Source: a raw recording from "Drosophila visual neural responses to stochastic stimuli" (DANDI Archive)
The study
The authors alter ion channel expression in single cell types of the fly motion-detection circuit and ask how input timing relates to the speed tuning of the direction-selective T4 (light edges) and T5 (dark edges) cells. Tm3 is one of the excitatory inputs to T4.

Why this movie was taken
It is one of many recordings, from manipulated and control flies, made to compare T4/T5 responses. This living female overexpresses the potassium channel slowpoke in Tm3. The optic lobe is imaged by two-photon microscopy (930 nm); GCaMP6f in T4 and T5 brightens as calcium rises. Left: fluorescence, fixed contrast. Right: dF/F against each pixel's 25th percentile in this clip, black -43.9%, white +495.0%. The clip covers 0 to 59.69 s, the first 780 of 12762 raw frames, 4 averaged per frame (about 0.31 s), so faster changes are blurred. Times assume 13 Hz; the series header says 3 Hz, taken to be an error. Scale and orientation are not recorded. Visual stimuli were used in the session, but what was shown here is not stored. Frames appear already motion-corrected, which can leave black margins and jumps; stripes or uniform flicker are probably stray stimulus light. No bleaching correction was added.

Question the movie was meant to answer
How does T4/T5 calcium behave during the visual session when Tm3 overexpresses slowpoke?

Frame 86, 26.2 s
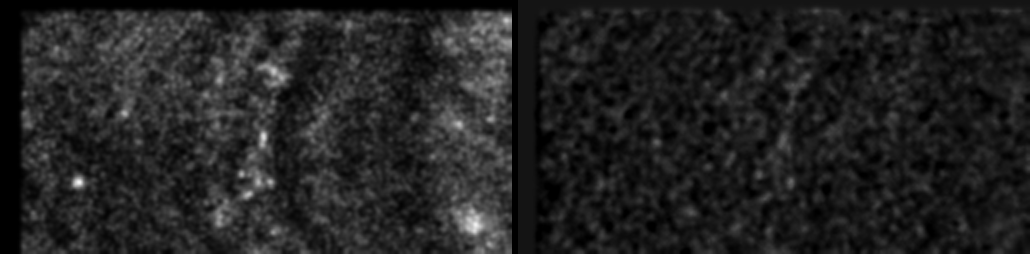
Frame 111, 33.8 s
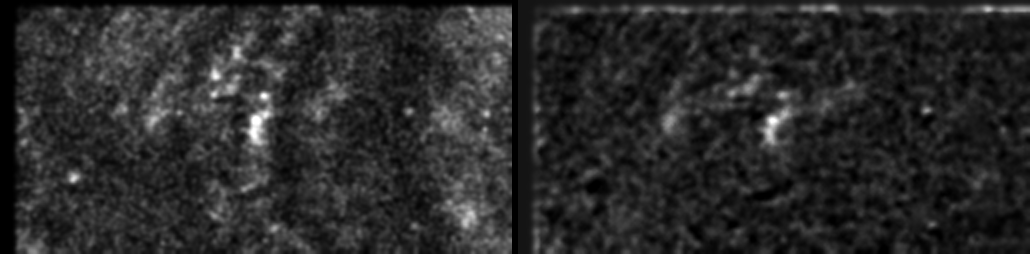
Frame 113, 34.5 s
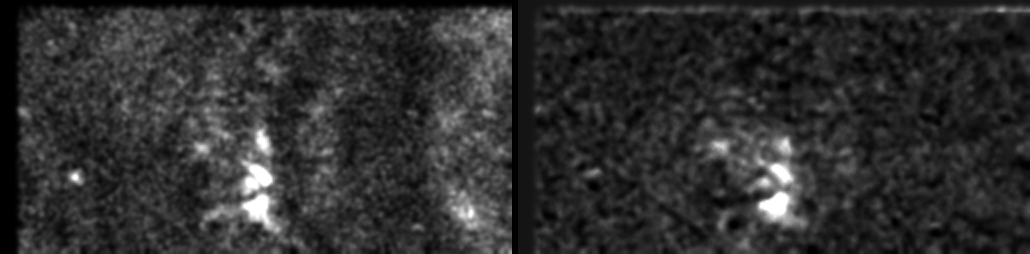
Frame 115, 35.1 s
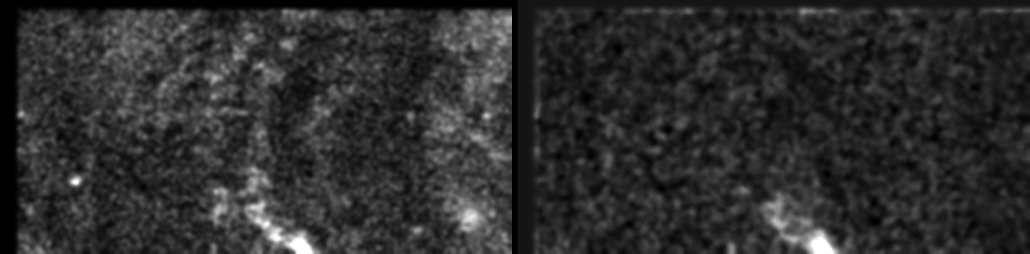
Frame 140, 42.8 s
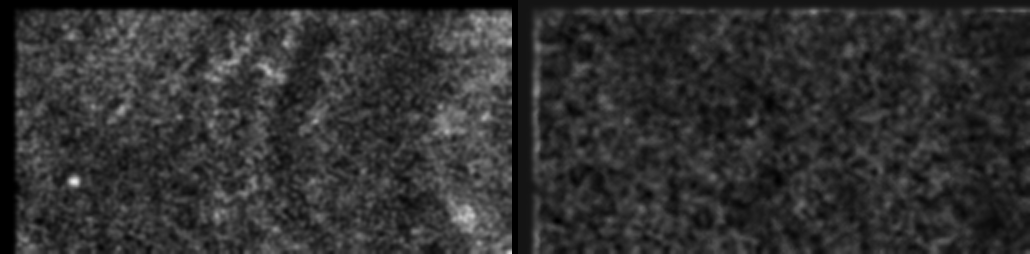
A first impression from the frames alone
A slow weak calcium rise follows both dark-edge waves in the same layer, even when the other layer carried the wave. Frames: after the fourth wave, which used this layer, its strands brighten again at 48.0-49.2 s and fade by about 53 s. After the second wave, which ran in the neighbouring layer, a fainter rise appears at 26.2 s in this layer and not in the one just used. Neither rising-light wave shows it. Inference: the after-rise belongs to one layer and to light decrement, not to leftover calcium in the swellings that were just active. Candidates are a slow dark response of one T5 subtype, release from inhibition after non-preferred motion, or late drive from a region outside the main receptive field. The tail lasts seconds, against about 0.6 s for an ordinary site, so a different process is plausible. A small focal change favouring this layer cannot be fully excluded.

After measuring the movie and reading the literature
Late calcium rise while the screen still darkens
After one of two dark edges in one fly, motion-detecting cells in one layer brightened weakly a second time for about three to five seconds, but mostly while the screen was still getting darker, so it may simply be a late response to the ongoing stimulus.

What could not be tested comes first. The stimulus record and the remaining raw frames were not available, so the late rise could not be averaged over repeats. There is one trial per edge, and the source paper could not be opened.

T4 and T5 cells report moving light and dark edges, with terminals in layers of the lobula plate. The first reader saw one layer brighten slowly after both dark edges and proposed a separate slow process.

The polarity guess is right: stray screen light rises in waves 1 and 3 and falls in waves 2 and 4.

The late rise is clear after one of the two dark edges. After wave 4, 4 of 4 sites along the layer brighten again more than in any edge-free window (prominence 68, 56, 32 and 73 against 52, 51, 28 and 50). One strand goes from 137 to about 190 units over a baseline of 72 and fades by about frame 173. After wave 2 only 1 of 4 sites, a patch at the top, does so; the strands show no more than a brief shoulder. After the bright edges, 0 of 4 do. The layer also took part in wave 2 itself, and neighbouring areas are raised, so the claim that it belongs to one unused layer fails.

Timing weakens the idea of an after-effect. The wave 4 rise begins with half of the darkening still to come, and the wave 2 patch peaks as darkening ends. In another fly the main waves arrive at frames 157-158, so the display was still driving edge responses then. The simplest account, inferred, is a T5 response to the later part of the same edge. The layer stays slightly raised at 167-173 after the light has nearly settled, which that account does not explain well.

Other measurements count against each reading. The second rise is more simultaneous than the main wave (0.94 against 2.31 frames of delay) but not fully so. That hints at wide-field drive, yet control T4 and T5 hardly respond to full-field flashes in the nearest paper opened, PMC13211874. The area resembling T5 dendrites is raised but has no second peak beyond chance. A bright cell at the right rises both times, so a small depth change remains possible, mainly in wave 2.

The effect recurs in 1 of 3 testable flies, a control in which 2 of 5 regions clearly show it after edge 4; that fly also has large edge-free fluctuations. The slowpoke manipulation is not implicated, but numbers are too small to compare genotypes.

Seen: one second rise in one layer. Untested: its cause, cell identity and generality.

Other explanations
1) Slow process in one T5 subtype or release from inhibition (first reader): for, B bias, 0 of 4 B sites after either bright edge, remainder at 167-173; against, overlap with darkening, not exclusive, mostly absent in wave 2. About 0.2.
2) Wide-field luminance drive: for, the late rise is more nearly simultaneous along B than the main wave (0.94 frames over 48 px, 95% 0.20-1.47, against 2.31, 2.10-2.42); against, the delay is not zero, the top patch comes later, and PMC13211874 reports that control T4/T5 hardly respond to full-field flashes. About 0.1.
3) Calcium or indicator tail: fails for wave 4 (dip, then rise), adequate for the wave 2 strands. About 0.1 overall.
4) Focus or tissue displacement: displacement regression leaves wave 4; the bright cell rising both times and the bead at 86-89 count for it, especially in wave 2. About 0.07 for wave 4.
5) Spontaneous activity: the repeat fly has large edge-free fluctuations in one layer (null up to 153, above its late rise of 63). About 0.02.
6) Slowpoke in Tm3: one control has it, another slowpoke fly lacks it. About 0.01; n is too small to compare genotypes.

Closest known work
Nearest: PMC13211874 (opened, passages). Same: GCaMP6f in T4/T5 terminals by lobula plate layer, moving ON/OFF edges and full-field flashes. Differs: control T4 and T5 hardly responded to full-field flashes; blocking C2/C3 raised ON-flash responses, while T5 light-offset responses were not affected. This counts against a wide-field reading here. No delayed second rise after a passing dark edge in the passages read. What is left as new: one such second rise, unaveraged.
PMC6917495 (opened, passages): T5 voltage with fast depolarisation and persistent trailing hyperpolarisation; the slow part is inhibitory.
PMC8371135 (opened, passages): Tm9, a T5 input, has sustained full-field OFF responses and a wide ON field; not T5 terminals after an edge.
PMC5582866 (opened, passages): layer directions, and T5 calcium receptive field broader than T4.
PMC5047565: abstract only; layer-wise terminal imaging.

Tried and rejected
My first draft said the late rise starts together along the layer: the measured delay is smaller than the main wave's but not zero, and the top patch lags. It also said two layers of the control repeat: only one of its three layers exceeds chance, and that layer has a smaller late rise after bright edge 3 too (15 against null 13). In rec_15982532 the automatic search flagged 'second rises' in the left region after edges 3 and 4 (43 and 71 against 12); these are the main waves there at f117 and f157-158, so not counted. In rec_15982489 some cells rise late after bright edge 3 (f117-122), so late rises are not dark-only in general. No duplicate frames; saturation only in main-wave frames. Block counts are inflated by motion and tails.
PROCESSING: averaging 4 raw frames blurs under about 0.31 s and cannot create a dip and a second rise over a second. Display scaling was undone and stray light subtracted. Single-plane imaging could turn a small depth shift into brightening (not fully excluded). The excerpt is 780 of 12762 raw frames, so one trial per edge could be chance.

